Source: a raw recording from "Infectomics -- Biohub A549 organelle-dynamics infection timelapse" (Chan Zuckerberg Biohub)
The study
Live human A549 lung adenocarcinoma cells carrying a fluorescent organelle reporter and a viral-infection sensor are filmed in 3D on Mantis, a combined label-free and light-sheet microscope, with or without virus. With this marker there are nine uninfected fields (well A2) and nine Zika fields (well B2).

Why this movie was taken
It is one field of the Zika set (MOI 5, well B2), collected to follow organelles during infection; nobody chose it for what it shows. Top panel: fluorescence projection, green = TOMM20 (mitochondria), magenta = mCherry infection sensor. From general knowledge, not the record, such sensors are anchored in the endoplasmic reticulum and move into the nucleus once cut by the viral protease. Bottom panel: label-free phase of the same field, one plane. 55 frames, 30 min apart, 3 to 30 h after infection, taking the archive's clock as the first frame; 0.186 µm per pixel. Frame 19 is empty (black). The projection may miss part of the cells' depth; gamma is 0.7, bright parts can saturate, and bleaching, drift and focus are uncorrected. Fields of one well may overlap, so they are not independent replicates.

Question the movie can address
Do sensor signal, mitochondria and cell shape change over this period, and if so when and in which cells?

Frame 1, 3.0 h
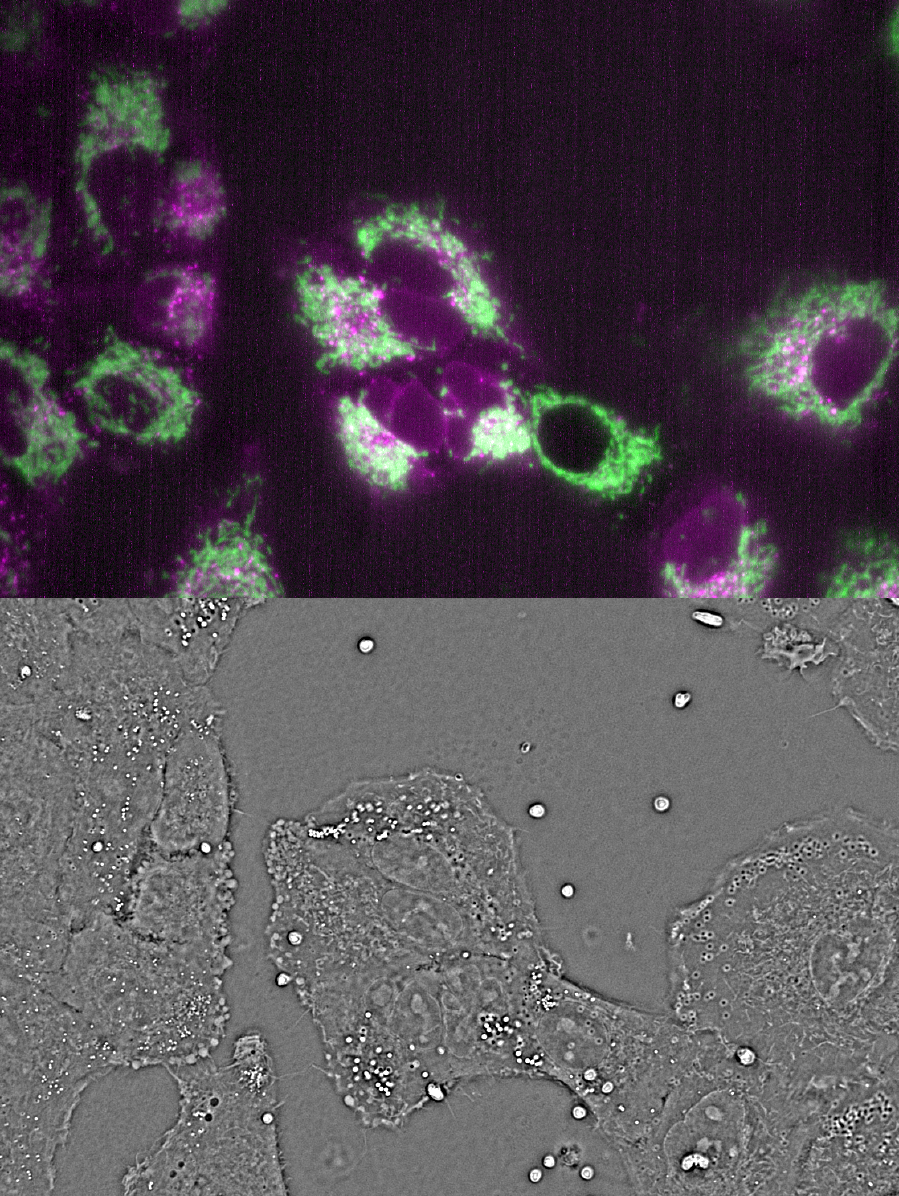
These A549 cells are epithelial, growing as spread islands with open substrate between them. TOMM20, a receptor of the outer-membrane import complex, marks their mitochondria, which form a dense perinuclear network with thin tubules reaching outward, often packed to one side of the nucleus. The sensor is presumably tethered to the ER. Zika's genome is translated at the ER, and the viral NS2B-NS3 protease should cut the sensor free to enter the nucleus. The movie can therefore ask which cells build up protease activity, and whether their mitochondria and shape change with it.

At 3 h the cells look intact: they are flat, with clear nuclei and nucleoli, ruffled or beaded free edges, and clusters of refractile granules, probably lipid droplets or other vesicles. The sensor is weak and uneven. In the central island it outlines nuclei faintly, as expected for an ER protein continuous with the nuclear envelope, but it also gives a dim haze over several nuclei, clearest in the lower pair and the second cell of the island. Abundant protease would be surprising this early, and nuclei in uninfected fields carry a similar haze, so I read it as baseline. The bright puncta among the mitochondria may be mCherry in lysosomes. The island's neighbour has a dark nucleus and almost no sensor, so it probably expresses little and could be infected without reporting it.

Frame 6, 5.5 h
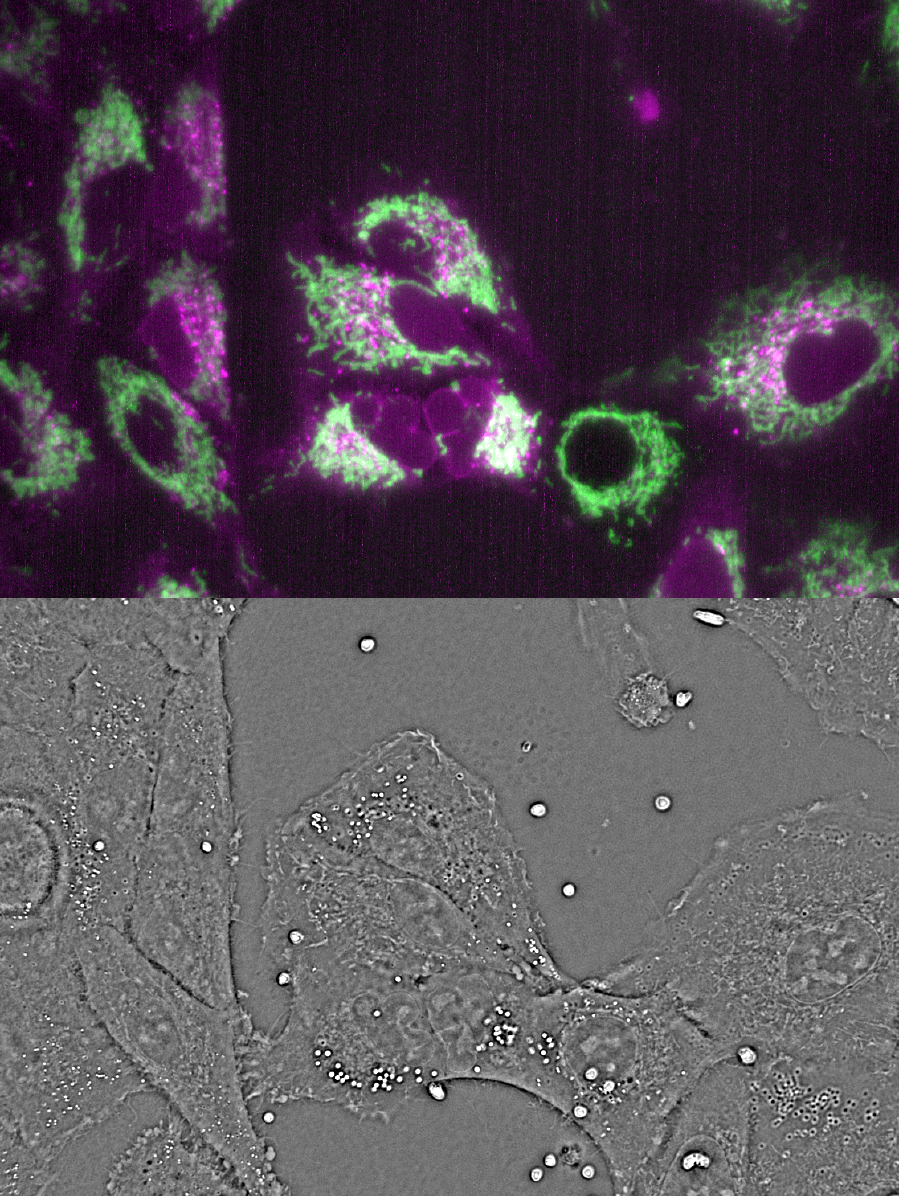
The cells are mainly moving and respreading, with no sign yet of a protease response. The left sheet loses its beaded margin by about 4 h, and its edge cells stretch along a smoother border, probably as actin tension reorganises there. The central island extends toward that sheet, and by about 5 h a ruffle from its lower left cell makes the first contact, while the large cell widens toward the island. Mitochondria follow these shape changes: in the island's upper cells, tubules spread and wrap further around the nuclei. The lower pair keeps compact mitochondria on opposite outer sides of facing nuclei, perhaps as sisters from a recent division.

Most nuclei keep the same sensor haze, which supports reading it as baseline. Only the second island cell's creeps up, by about a fifth, a change that cytoplasm lying over the nucleus could produce. The low-expressing neighbour's nucleus stays dark. By 5.5 h one cell at the sheet's outer edge has rounded up, probably for mitosis, though early detachment is possible. A sensor-bearing body without visible TOMM20 enters the open area, trailing a strand; it may be a protrusion or cell fragment.

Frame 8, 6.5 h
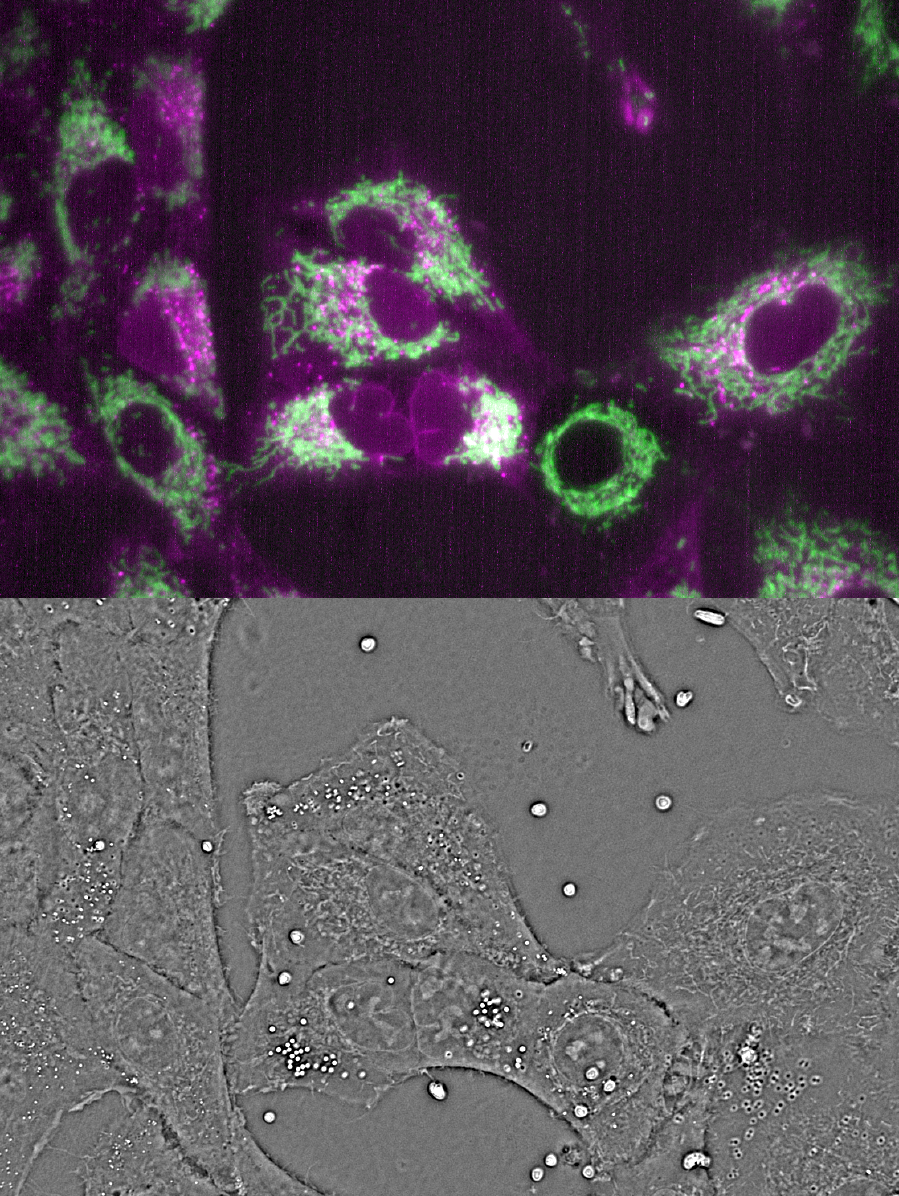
The cells are still dividing, migrating and making contacts, with no convincing protease response. The rounded cell at the left sheet's outer edge appears as two adjoining round bodies at 6.0 h and has flattened by 6.5 h, which favours mitosis over detachment. The lower pair's sensor-outlined nuclei become less lobed and the right one fuller, as expected if recently divided nuclei are still expanding and smoothing their envelopes, though rotation could contribute.

The body in the open area is better read as a protrusion from a cell above than as a fragment: its stalk widens, TOMM20 appears along it and in its tip, and the tip folds into finger-like ruffles. The island's first contact with the left sheet widens into a continuous bridge, and mitochondrial tubules extend into it. The large cell's nucleus and mitochondria shift toward the island, probably with migration, while the mitochondrial strand reaching ahead at 6.0 h largely withdraws. Nuclear haze stays level in most cells and continues its slow creep in the second island cell; the low expressor's nucleus stays dark.

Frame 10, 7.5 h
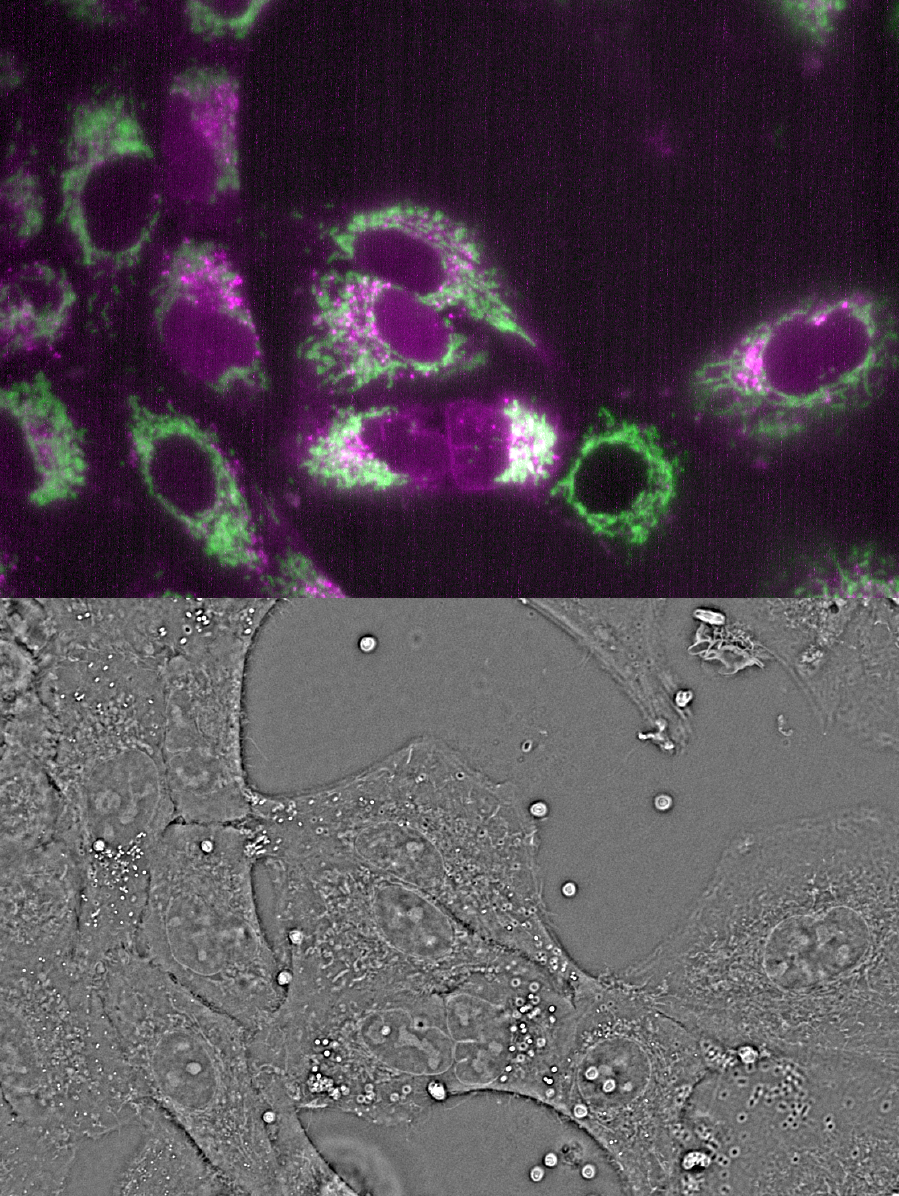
The cells are consolidating contacts into a more continuous epithelium, and one of them may be starting a sensor response. The island's upper corner joins the left sheet by 7.0 h, and by 7.5 h only a slit separates them lower down, as expected if adhesions spread along the meeting edges. The nearby sheet cell repositions its organelles: mitochondria and sensor puncta leave the gap-facing side and gather above the nucleus. The topmost island cell draws its mitochondria into a tapered bundle toward the large cell, probably along microtubules in the stretched cytoplasm.

The protrusion loses sensor and TOMM20 signal from its tip while its fingers gather, consistent with organelles withdrawing, although thinning could contribute.

The lower pair's nuclei remain tightly apposed, and the right one keeps an internal sensor-lined fold, so envelope smoothing is incomplete; one binucleate cell is also possible. The second island cell's nuclear sensor now stands about half above its 3 h level after a steady climb, while the topmost cell, the large cell and the lower pair have barely changed. Such a one-cell rise fits early cleavage, but flattening could still contribute. The low expressor's nucleus stays dark.

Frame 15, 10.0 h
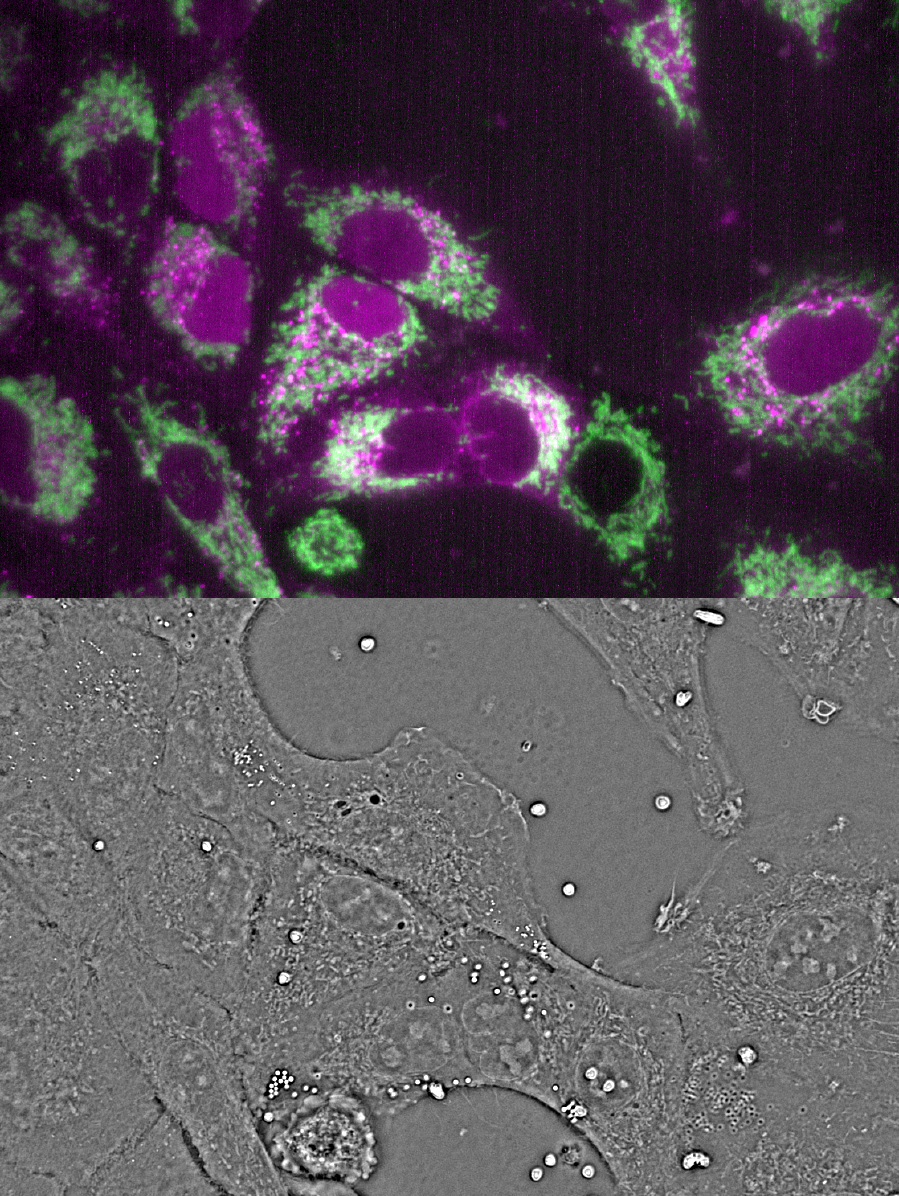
Several sensor-bearing cells now accumulate sensor in their nuclei, the first candidate protease response. The second island cell, already rising, gains another 60% between 7.5 and 10 h, and from about 8 h the two upper sheet cells facing the gap follow, with slower rises in the large cell and the topmost island cell. The lower pair stays level, the low expressor stays dark and some sheet cells remain dim, so a uniform imaging change is unlikely. Nuclei in uninfected fields do not fill in this way. Low-level cleavage is therefore likely, but rising expression or nuclear reorientation could contribute, and ER and punctate signal persists.

These cells show no mitochondrial collapse. The second island cell sends tubules toward the closing slit, the topmost withdraws its tapered bundle, and the large cell's mitochondria spread around its nucleus. The lower pair's nuclei become rounder. The cell above the gap moves mitochondria into its protrusion by 9.5–10 h, so the earlier withdrawal was temporary.

A round, blebbed cell with TOMM20 but little sensor comes into focus beside the island, probably settling from above; whether it is dying is unclear.

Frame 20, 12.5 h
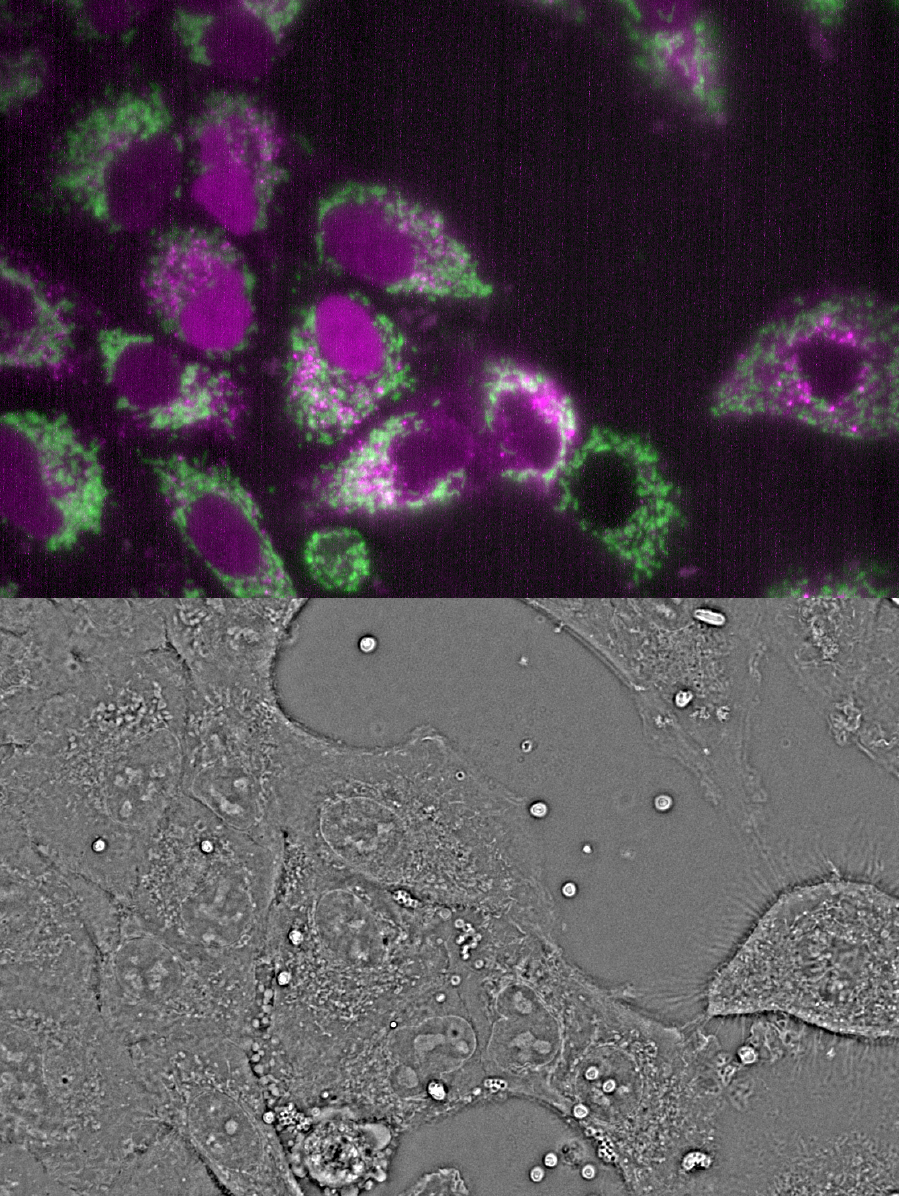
The large isolated cell appears to be entering mitosis. Flat at 11.5 h with a sensor-filled nucleus, by 12.5 h it has pulled its margins in, leaving fine retraction fibres. Its nucleoli are no longer distinct, and a smaller, sensor-poor centre replaces the nuclear signal. Nuclear-envelope breakdown would release a soluble sensor pool into the cytoplasm, leaving chromosomes to exclude it. Stress contraction remains possible; daughters would settle it.

Elsewhere, nuclear sensor keeps rising in the two sheet cells facing the gap and, from a low start, in the elongated sheet cell, while the second island cell stays brightest but begins to level off. The low expressor stays dark, and the lower pair's nuclei remain weak despite strong cytoplasmic sensor, so accumulation does not simply follow expression. This fits uneven protease activity without proving it; mitochondria remain spread around the brightest nuclei.

A small cell from the left edge crawls in beneath the two sheet cells by 12.5 h. The lower pair's nuclei separate, favouring two cells over one binucleate cell. The cell above the gap first reaches further, with mitochondria near its tip at 10.5–11 h, then draws its organelles back, leaving thin attached strands. The round, blebbed cell shrinks and loses about 40% of its TOMM20 signal, probably degenerating.

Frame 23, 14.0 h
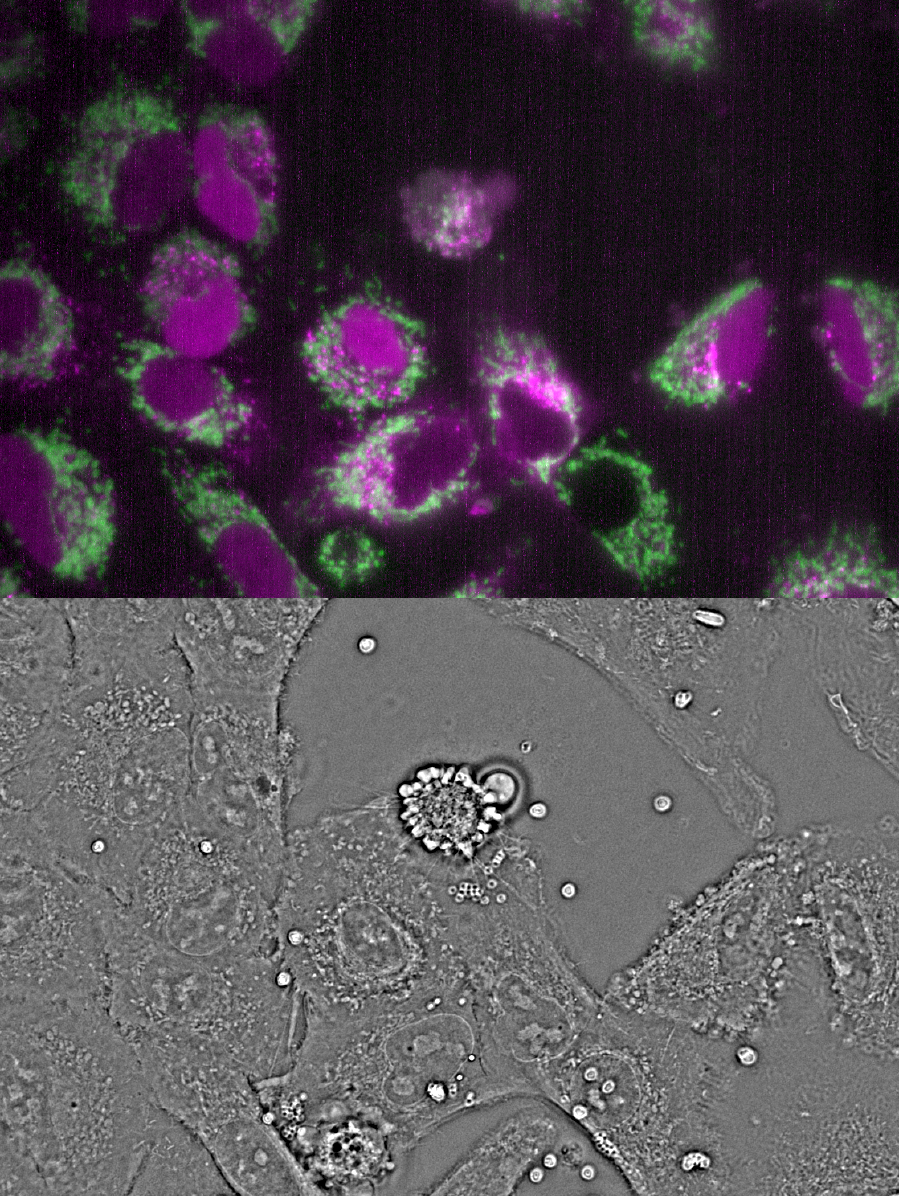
The large cell completes mitosis, settling the earlier question. By 13.0 h it has become two daughters, each with bright sensor gathered near its centre, probably on reforming nuclear membranes. By 13.5–14 h sensor fills both daughter nuclei to at least their mother's level, while mitochondria occupy their outer sides. This rapid refilling supports a soluble, importable sensor pool, although it does not prove protease cleavage.

The topmost island cell dies abruptly. Flat at 12.5 h, it has collapsed into a blebbing body by 13.0 h and is round by 14.0 h. Its nuclear sensor pattern is lost, diffuse sensor enters a large bleb, and TOMM20 becomes a blurred central mass. Apoptosis is likely. Its nuclear sensor had nearly doubled since 3 h, so infection is a plausible cause, but it was only half as bright as that of the surviving second island cell.

Neighbours spread into the vacated space, sending mitochondria toward it, probably helping reseal the sheet. The lower pair's nuclei remain weak, and the low expressor's stays dark.

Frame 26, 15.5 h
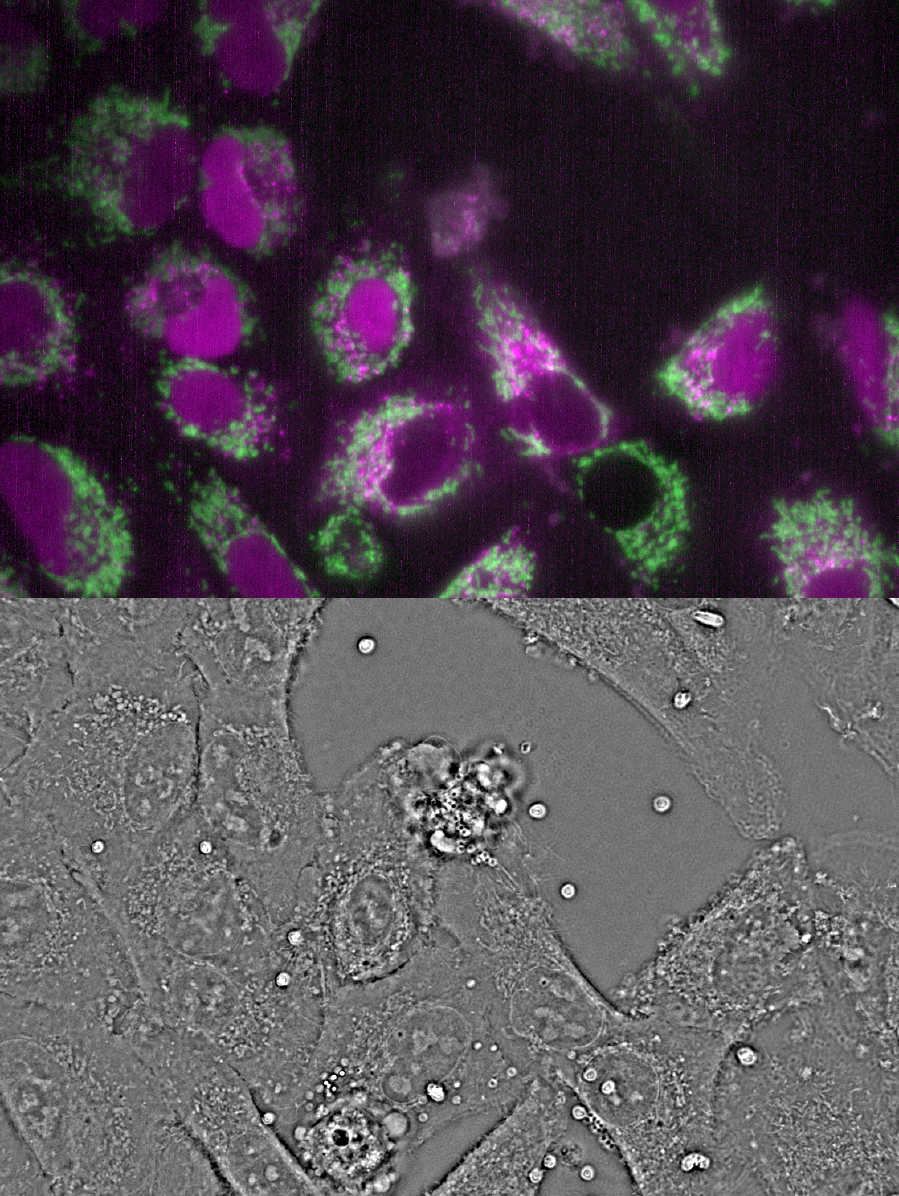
The infection signature is becoming clearer in the two upper sheet cells facing the gap. Their sensor-filled nuclei are now sharply indented, curving around a rounded, reticular sensor-bearing zone with mitochondria mostly at its outer side. Zika and related viruses remodel juxtanuclear ER into replication compartments that can dent the nucleus, so this probably reflects infection, though lobing or a crowded Golgi could look similar. Nuclear sensor also rises in the sheet cell just below them, while the lower pair stays weak.

The dead topmost cell loses TOMM20 by 14.5–15.0 h, then breaks into a cluster of bodies with fading sensor by 15.5 h, supporting apoptosis followed by leakage. A ruffled lamella, probably from the second island cell, advances beside it. The lower pair's right cell polarises toward it too, extending mitochondria and ER ahead while its nucleus shifts rearward.

A cell below the daughters contracts on retraction fibres at 14.5 h and is spread again by 15.5 h; mitosis is likely, but it lies partly out of view.

